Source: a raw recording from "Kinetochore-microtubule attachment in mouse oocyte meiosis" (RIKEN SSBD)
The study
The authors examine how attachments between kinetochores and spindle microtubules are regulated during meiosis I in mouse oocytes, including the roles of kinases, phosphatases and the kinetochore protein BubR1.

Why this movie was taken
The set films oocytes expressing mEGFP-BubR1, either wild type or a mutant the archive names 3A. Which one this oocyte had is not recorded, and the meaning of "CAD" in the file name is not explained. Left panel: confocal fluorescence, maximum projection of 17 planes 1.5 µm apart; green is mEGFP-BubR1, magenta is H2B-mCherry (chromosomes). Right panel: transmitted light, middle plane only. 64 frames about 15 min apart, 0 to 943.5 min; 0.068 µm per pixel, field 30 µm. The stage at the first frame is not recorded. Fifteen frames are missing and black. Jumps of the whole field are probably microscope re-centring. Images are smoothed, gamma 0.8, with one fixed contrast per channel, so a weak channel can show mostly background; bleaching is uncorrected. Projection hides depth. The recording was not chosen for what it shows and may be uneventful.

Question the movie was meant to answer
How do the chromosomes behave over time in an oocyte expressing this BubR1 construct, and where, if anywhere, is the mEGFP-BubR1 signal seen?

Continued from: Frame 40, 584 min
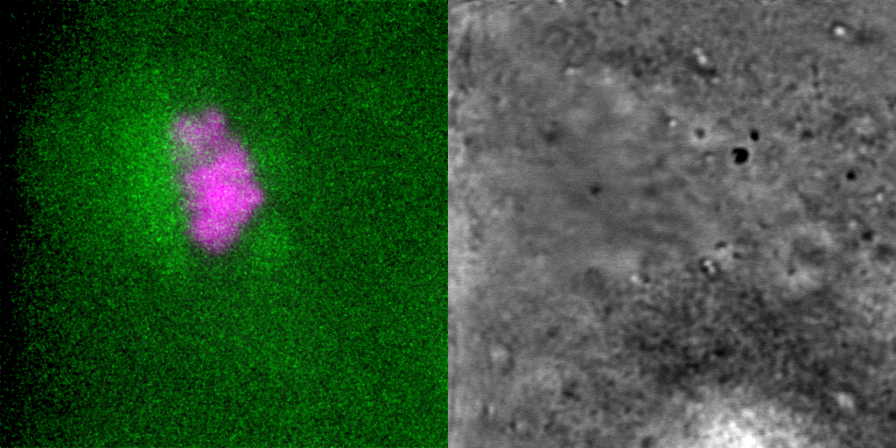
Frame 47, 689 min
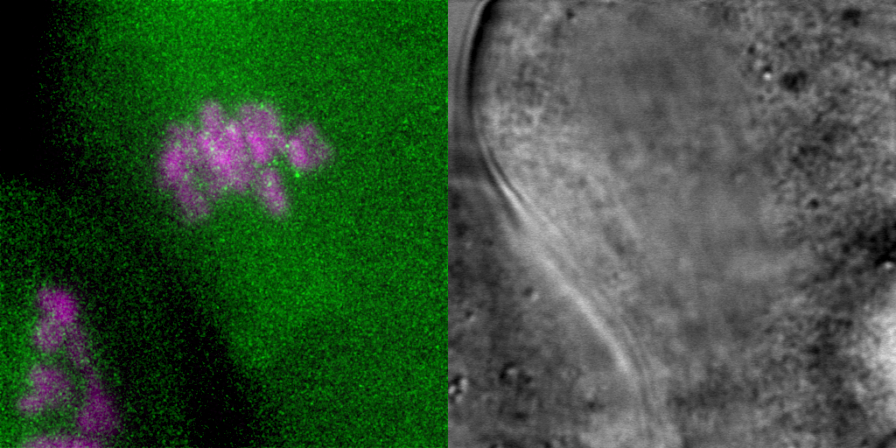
The oocyte has entered prometaphase II and is loading BubR1 again, but its chromosomes scatter before they begin to regroup. The compact H2B-mCherry mass of 599 min becomes a slender row about 14 µm long by 614 min, and mEGFP-BubR1 foci reappear along it. Sister kinetochores, which must now attach to opposite poles, are probably recruiting BubR1 as new attachments form. The zone of diffuse BubR1 is elongated in nearly the same direction as the row, so the chromosomes are probably strung along the young spindle rather than held across it as a plate.

By 644 min the row has opened into separate bodies spread over about 20 µm, with bright foci between them and one chromosome or fragment about 6 µm beyond the rest, near the cortex; it is still there at 659 min. Such excursions need not be abnormal, since other mouse oocytes show chromosomes up to 15 µm from the centre at this stage (PMC6680117). By 689 min the group has gathered into an irregular cluster about 11 µm wide, now lying across the diffuse zone, and small foci persist. The stray is not seen, but its expected place is at or beyond the edge of the field, so its fate is unknown.

At 689 min a second condensed set lies in a dimmer cell across a dark gap, bounded by a distinct oocyte margin. This is probably the first polar body, supporting completed division, but overlap and cropping prevent judging whether segregation was equal.

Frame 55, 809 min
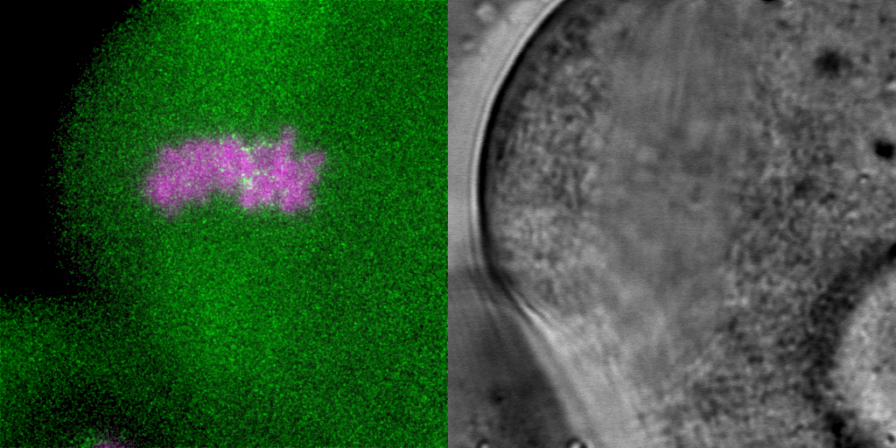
The oocyte is congressing its meiosis II chromosomes into a plate, so the loosening noted at 689 min was temporary. The H2B-mCherry group is still open at 704 min, with a finger-like body projecting from it. It thins from about 9 µm to 7–8 µm by 764 min and to 5–6 µm by 809 min, while staying 11–12 µm long. Rotation toward edge-on could contribute, but the projecting body has also joined the mass.

A smooth, organelle-poor zone now extends from both faces of the plate, carries more diffuse mEGFP-BubR1, and shows faint streaks perpendicular to the plate. Because these streaks continue beyond the chromosomes, they probably reflect spindle fibres, with the spindle lying roughly parallel to the nearby cortex, as is usual in mouse metaphase II.

BubR1 foci persist, mainly clustered in one part of the plate, suggesting that some sister kinetochores still have immature attachments. The probable polar-body chromosomes have almost left the field, so segregation remains unjudged.

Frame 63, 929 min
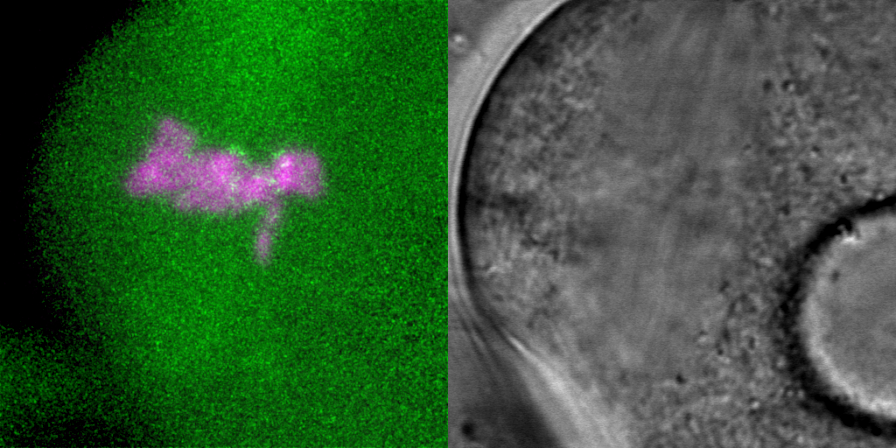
The oocyte holds a meiosis II spindle, but some chromosomes are not stably kept at its equator. H2B-mCherry shows a rounded body about 2 µm across protruding from one face of the plate at 854 min and standing clear of it by 869 min. By 899 min no separate body remains there, so it has probably been drawn back, but a rod now projects from the same face near the plate's other end. By 914 min that rod is gone and a rounded body again abuts the first end. At 929 min a slim rod about 4 µm long extends from the opposite face, roughly along the spindle streaks. Bodies therefore leave and rejoin the plate within one or two frames, at different places. They may be chromosomes slipping poleward, or arms pushed outward while their kinetochores stay in the plate; single chromatids are also possible.

mEGFP-BubR1 foci persist in one part of the plate, none clearly on the last rod's tip, so some attachments are probably still immature. In other mouse eggs, more than 20% of attachments at metaphase II are merotelic or lateral (PMC6680117), so imperfect attachment at this stage is not unusual.

No two sets separate, so anaphase II has not begun. Unfertilised mouse eggs normally arrest at metaphase II because Emi2 inhibits APC/C.

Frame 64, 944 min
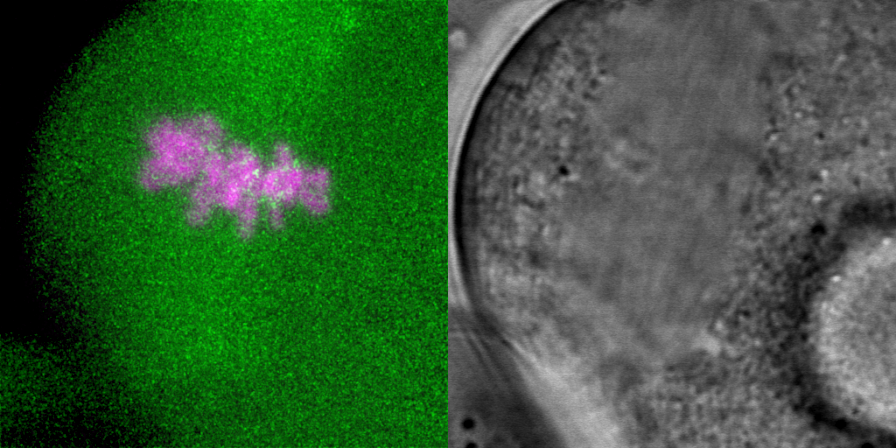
The oocyte keeps its meiosis II chromosomes near the spindle equator, and the displaced rod is no longer separate. H2B-mCherry shows only a short stub, about 2 µm long, near where the 4 µm rod extended at 929 min, so its chromosome was probably drawn back toward the plate, although a tilt could also shorten it.

Several similar stubs now project from both faces. They are probably chromosome arms: mouse centromeres lie at chromosome ends, so arms can protrude while kinetochores stay near the equator. This makes an extended arm somewhat more likely than a lost chromosome for the earlier rod, without excluding brief slippage. The plate remains ragged and about 13 µm long.

mEGFP-BubR1 foci persist in the same part of the plate, suggesting locally immature attachments. The organelle-poor spindle zone remains, and no chromatid sets separate, so the recording ends without anaphase II. The movie cannot identify the BubR1 version or establish whether the first division was accurate.

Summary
In meiosis I, a mouse oocyte must attach homologous kinetochores to opposite poles of a spindle built without centrosomes, then separate the homologues. Kinetochores with missing or immature attachments are known to recruit BubR1, which supports the checkpoint and brings in PP2A-B56 to stabilise attachments.

This oocyte began in prophase (0 min), with chromatin around an intact nucleolus. The nuclear envelope lost its barrier at 45–60 min, and BubR1 foci were clear by 90 min. Bivalents spread apart with many kinetochores facing inward (120–150 min), then increasingly lay along a shared axis with foci at opposite ends (165–300 min), probably under bipolar pull. Diffuse BubR1 filled an elongated, probably spindle, zone on the same axis, which later turned with the rods. Foci dimmed from about 314 min without disappearing, and most bivalents formed a loose plate only by about 509 min. Anaphase I followed at 524–539 min. After a compact, interkinesis-like stage (584–599 min), meiosis II chromosomes regained foci at 614 min, scattered by 644 min and congressed by 809 min, but bodies kept leaving and rejoining a ragged plate to 944 min, without anaphase II.

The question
The movie answers this partly. Chromosomes condensed, spread, became oriented, congressed late and incompletely, divided, and reassembled around a meiosis II spindle. mEGFP-BubR1 was diffuse in the cytoplasm, enriched in the spindle region, and concentrated at kinetochores: no foci at 0–60 min, clear at 90 min, strong at inward or opposite chromosome ends at 150 and 300 min, and dimmer but still distinguishable at 389–449 min. A few foci persisted at 509 min, none was clear at 539–554 min, and foci returned in meiosis II (614–944 min). Between about 434 and 554 min a refractile droplet shaded part of the field, so intensities there are unreliable. Frames at 509–539 min show division despite an unaligned bivalent; 554 min cannot follow both sets. With no recorded genotype, control or microtubule label, the behaviour cannot be attributed to wild-type or 3A BubR1, and segregation accuracy remains unknown.

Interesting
BubR1 foci dimmed by about 40% between 300 and 389 min, two hours before a plate formed, yet about 30 stayed above noise. Attachments may mature before congression. Two other oocytes in the set that divided also dimmed beforehand, so this need not be peculiar to this cell. I am moderately confident in the partial loss, less so in its cause. Quantify foci against a constitutive kinetochore marker, alongside cold-stable microtubules, in both constructs.

Anaphase I began nearly 8 h after envelope breakdown, with one bivalent near a pole and a possible laggard. The two dividing oocytes took about 5–6 h, and a third had not divided by 960 min, so timing varies; their genotypes are also unrecorded. The checkpoint may tolerate one misaligned bivalent, as known in oocytes (PMC3898714), or this construct may weaken it. I am fairly sure of the outlier, unsure of missegregation. Track every kinetochore, measure securin destruction, and count chromosomes in the egg.

Meiosis II congression took about 3 h from individualisation, against 70 ± 20 min in other mouse oocytes (PMC6680117), and foci persisted in one part of the plate. Some sister kinetochores may remain poorly attached, or single chromatids may be present. I have low confidence in the cause, as chromosomes overlap, arms can protrude and imaging conditions differ. Image kinetochores with microtubules in 3D, and compare Mad2 and BubR1 after chromosome counting.

